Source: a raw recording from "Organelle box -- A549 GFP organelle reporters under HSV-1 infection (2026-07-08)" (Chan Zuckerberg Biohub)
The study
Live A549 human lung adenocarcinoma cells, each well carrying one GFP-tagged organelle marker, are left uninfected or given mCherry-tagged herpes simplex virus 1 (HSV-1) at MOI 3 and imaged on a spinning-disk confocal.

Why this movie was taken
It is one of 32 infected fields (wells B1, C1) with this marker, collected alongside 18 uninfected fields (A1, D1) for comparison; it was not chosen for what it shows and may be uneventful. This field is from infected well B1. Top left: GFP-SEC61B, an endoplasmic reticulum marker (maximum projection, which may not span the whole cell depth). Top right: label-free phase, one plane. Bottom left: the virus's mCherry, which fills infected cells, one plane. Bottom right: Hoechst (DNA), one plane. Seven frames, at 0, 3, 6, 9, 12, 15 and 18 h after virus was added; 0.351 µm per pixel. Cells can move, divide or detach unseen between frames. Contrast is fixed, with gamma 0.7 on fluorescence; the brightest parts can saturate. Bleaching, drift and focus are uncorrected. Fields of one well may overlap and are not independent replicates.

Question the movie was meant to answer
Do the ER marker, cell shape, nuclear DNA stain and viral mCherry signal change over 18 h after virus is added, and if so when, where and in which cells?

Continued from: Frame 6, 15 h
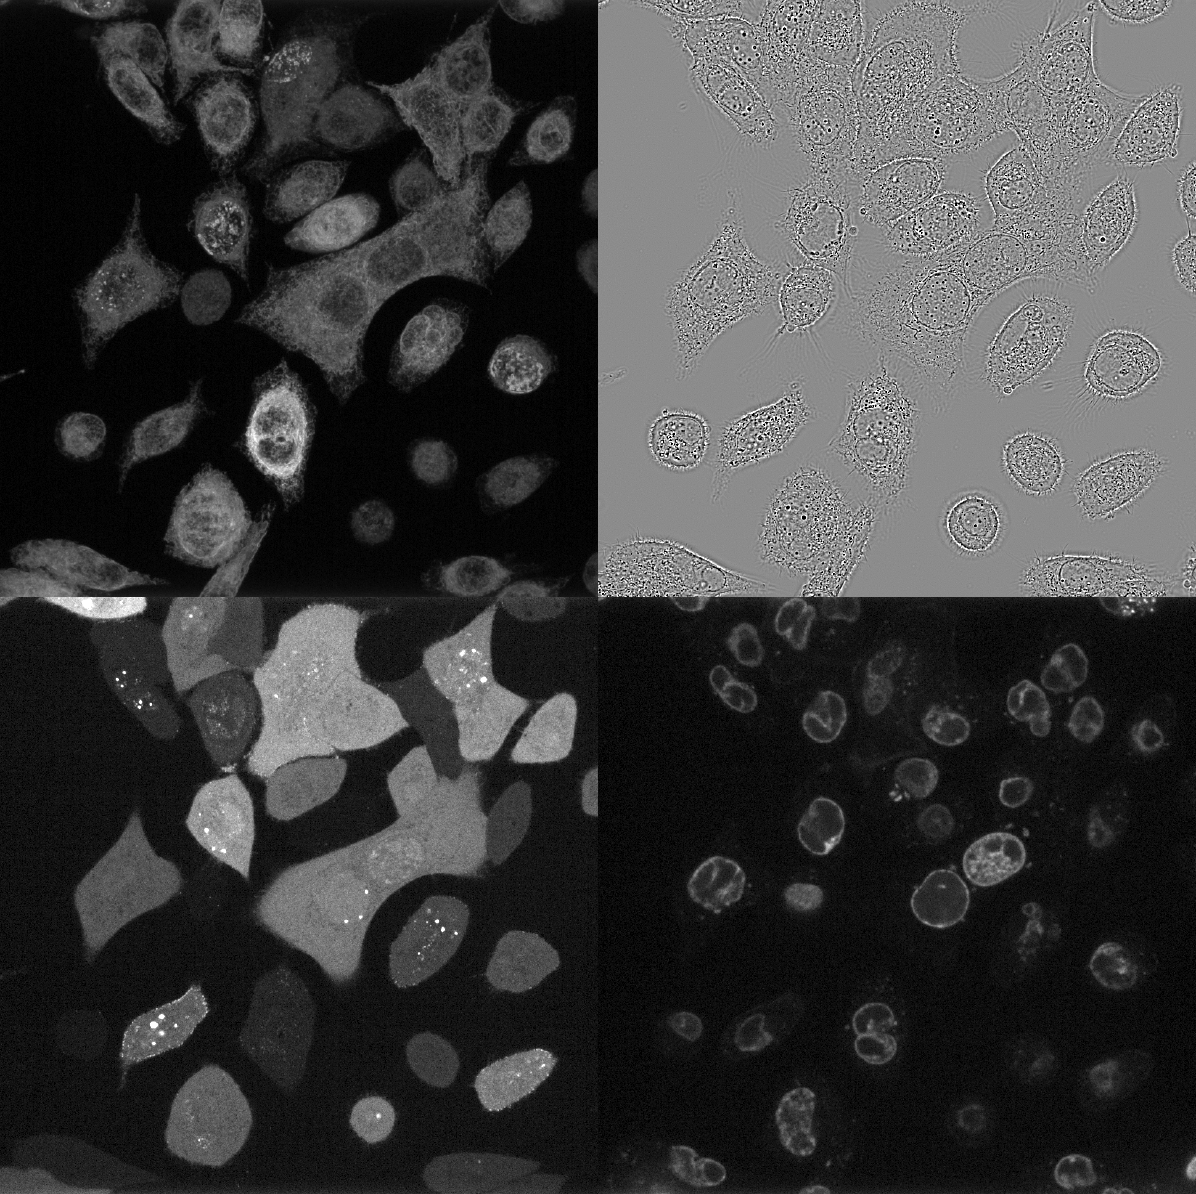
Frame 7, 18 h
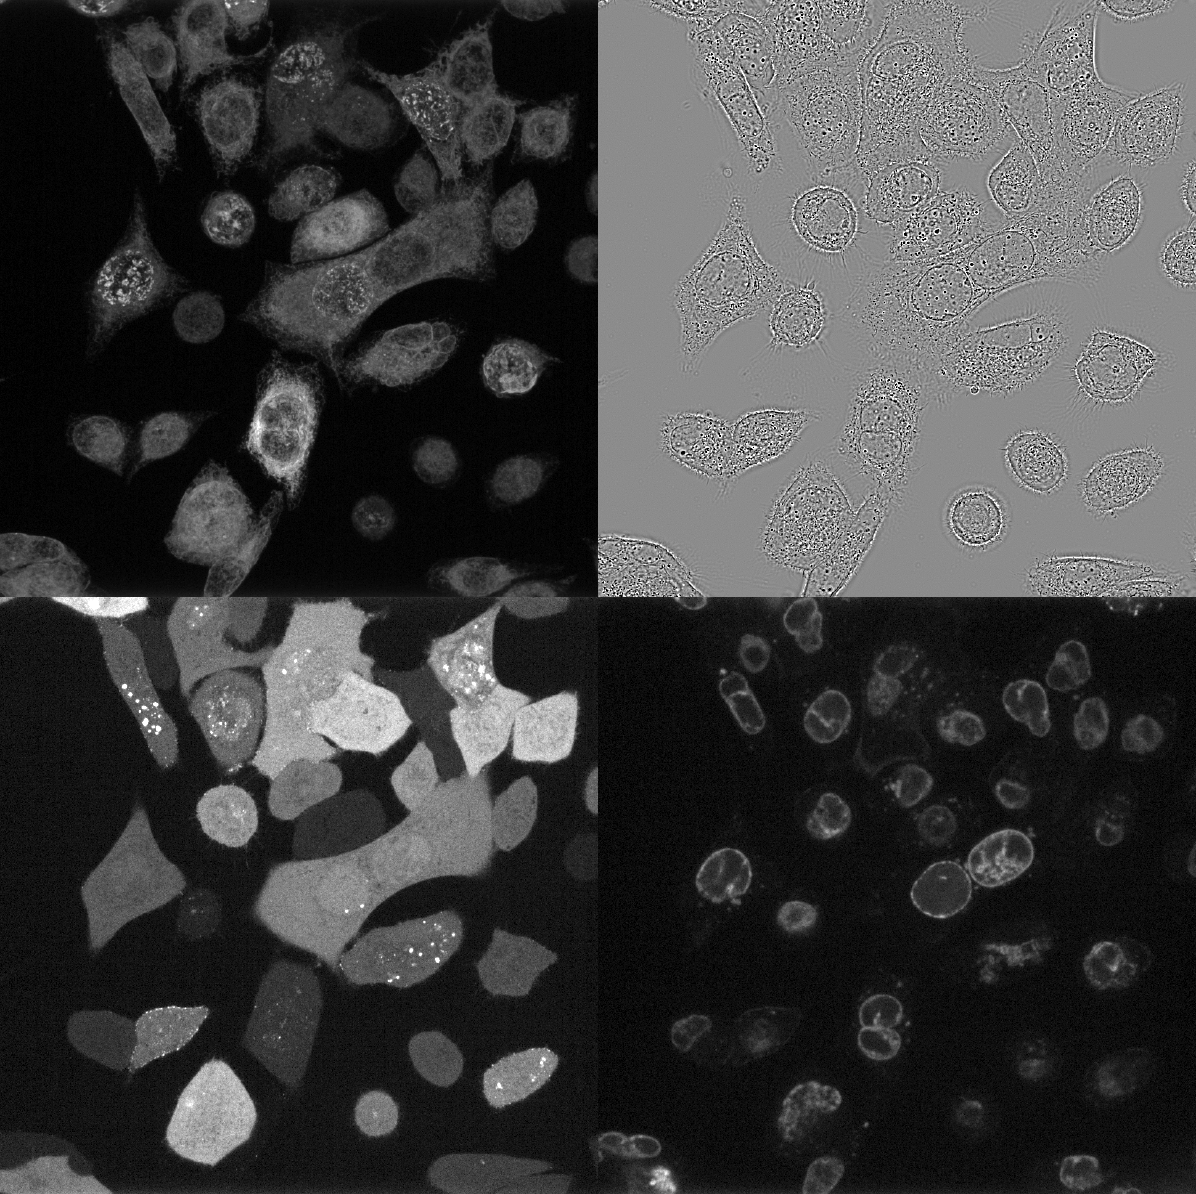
HSV-1 expression has now reached nearly every cell, while ER remodelling tracks individual nuclei rather than whole cells. In the central fused body, GFP-SEC61B puncta have appeared over the hollowed nucleus but not over its partner, where chromatin is still collapsing into coarse clumps. The larger multinucleate body repeats this: puncta still cover one nucleus and spare the abutting one, with a second cluster alongside. Because such nuclei appear to share cytoplasm, a local cause such as advanced replication or capsid egress at that nuclear envelope is probable, though the projection can't place the puncta in outer membrane rather than overlying ER.

Puncta have coarsened over the diamond-shaped cell's nucleus and appeared in another cell whose mCherry is lower than its neighbours'. mCherry level therefore doesn't predict them: the large cell beside the binucleate one brightened strongly and its chromatin broke into clumps, yet its ER stays diffuse.

The previously dark bright-ER cell above the fused body is now faintly positive, as are late rounded cells. The first punctate cell has put out short processes but stays contracted, at about half its 12 h area, and another punctate cell has rounded. I see no clear lysis by 18 h.

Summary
HSV-1 delivers its DNA to the nucleus, where, from other work, viral replication displaces host chromatin (PMC5378911) and new capsids leave through the nuclear envelope, a membrane continuous with the ER. In these A549 cells, rounding and retraction began by 3 h, before any mCherry was detectable, and cell cover fell from about 58% to 43% of the field by 6 h; some cells later respread. Viral expression crossed the reporter's threshold in a few cells by 6 h, in about a dozen clearly by 9 h, about twenty-five by 12 h and nearly all by 18 h, so infection advanced asynchronously. From 9 h, chromatin in many positive cells withdrew into rims, crescents and strands, consistent with replication compartments. One large multinucleate body probably formed by fusion between 3 and 9 h, and two central cells probably fused between 9 and 12 h. GFP-SEC61B puncta appeared over one hollowed nucleus at 12 h, then over more at 15 and 18 h, while other infected cells kept diffuse ER. Most cells stayed attached, and I saw no clear lysis.

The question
The movie, with two uninfected and two other infected fields for comparison, answers largely yes. All four readouts change: shape from 3 h, in cells without detectable mCherry; mCherry from 6 h (widespread from 9 h); chromatin clearly from 9 h, mainly in positive cells; and ER puncta from 12 h, over nuclei of a subset of positive cells. The 9, 15 and 18 h frames show nuclear and ER changes best. The uninfected fields kept spreading, with only occasional rounded cells, some mitotic, and showed no mCherry, hollowed nuclei or nuclear ER puncta; the other infected fields showed retraction, hollowing and some puncta. Attribution to infection is strongest for mCherry, strong for chromatin hollowing, and probable for ER puncta and field-wide retraction by 6 h; the rounding of single cells at 3 h stays uncertain. Hoechst also dims in uninfected fields, so dimming alone is weak evidence. Three-hour gaps blur the order of events, and few fields were compared.

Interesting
1. In the central fused body, ER puncta lie over the fully hollowed nucleus but not over its partner (18 h); the larger multinucleate body also has a punctate nucleus abutting an unaffected one (15–18 h). A signal local to each nucleus, perhaps capsid egress, could drive them. Confidence is moderate, from two bodies. Test: image in 3D with lamin and capsid markers, block replication or nuclear egress, and use correlative electron microscopy.

2. The two central cells differed about twofold in GFP at 9 h and became one body with nearly even GFP by 12 h; their mCherry was already similar at 9 h. The earlier body likewise shared mCherry before its GFP became smooth, and a field of another infected well formed a multinucleate body. Soluble contents may mix before ER does, and glycoprotein-driven fusion could spread infection without released virus. Confidence is fairly high for the central fusion, moderate for the earlier one and low for cause and order. Test: mix cells with differently labelled cytoplasm, image every few minutes, and block gB after entry.

3. The binucleate cell's ER condensed into bands and bodies (6–9 h), then dispersed by 12 h, before its mCherry became clear at 15 h. This could be reversible ER stacking from early infection, marker overexpression or stress. Confidence is high for reversal, low for cause. Test: compare matched GFP levels in uninfected cells and track endogenous ER markers.

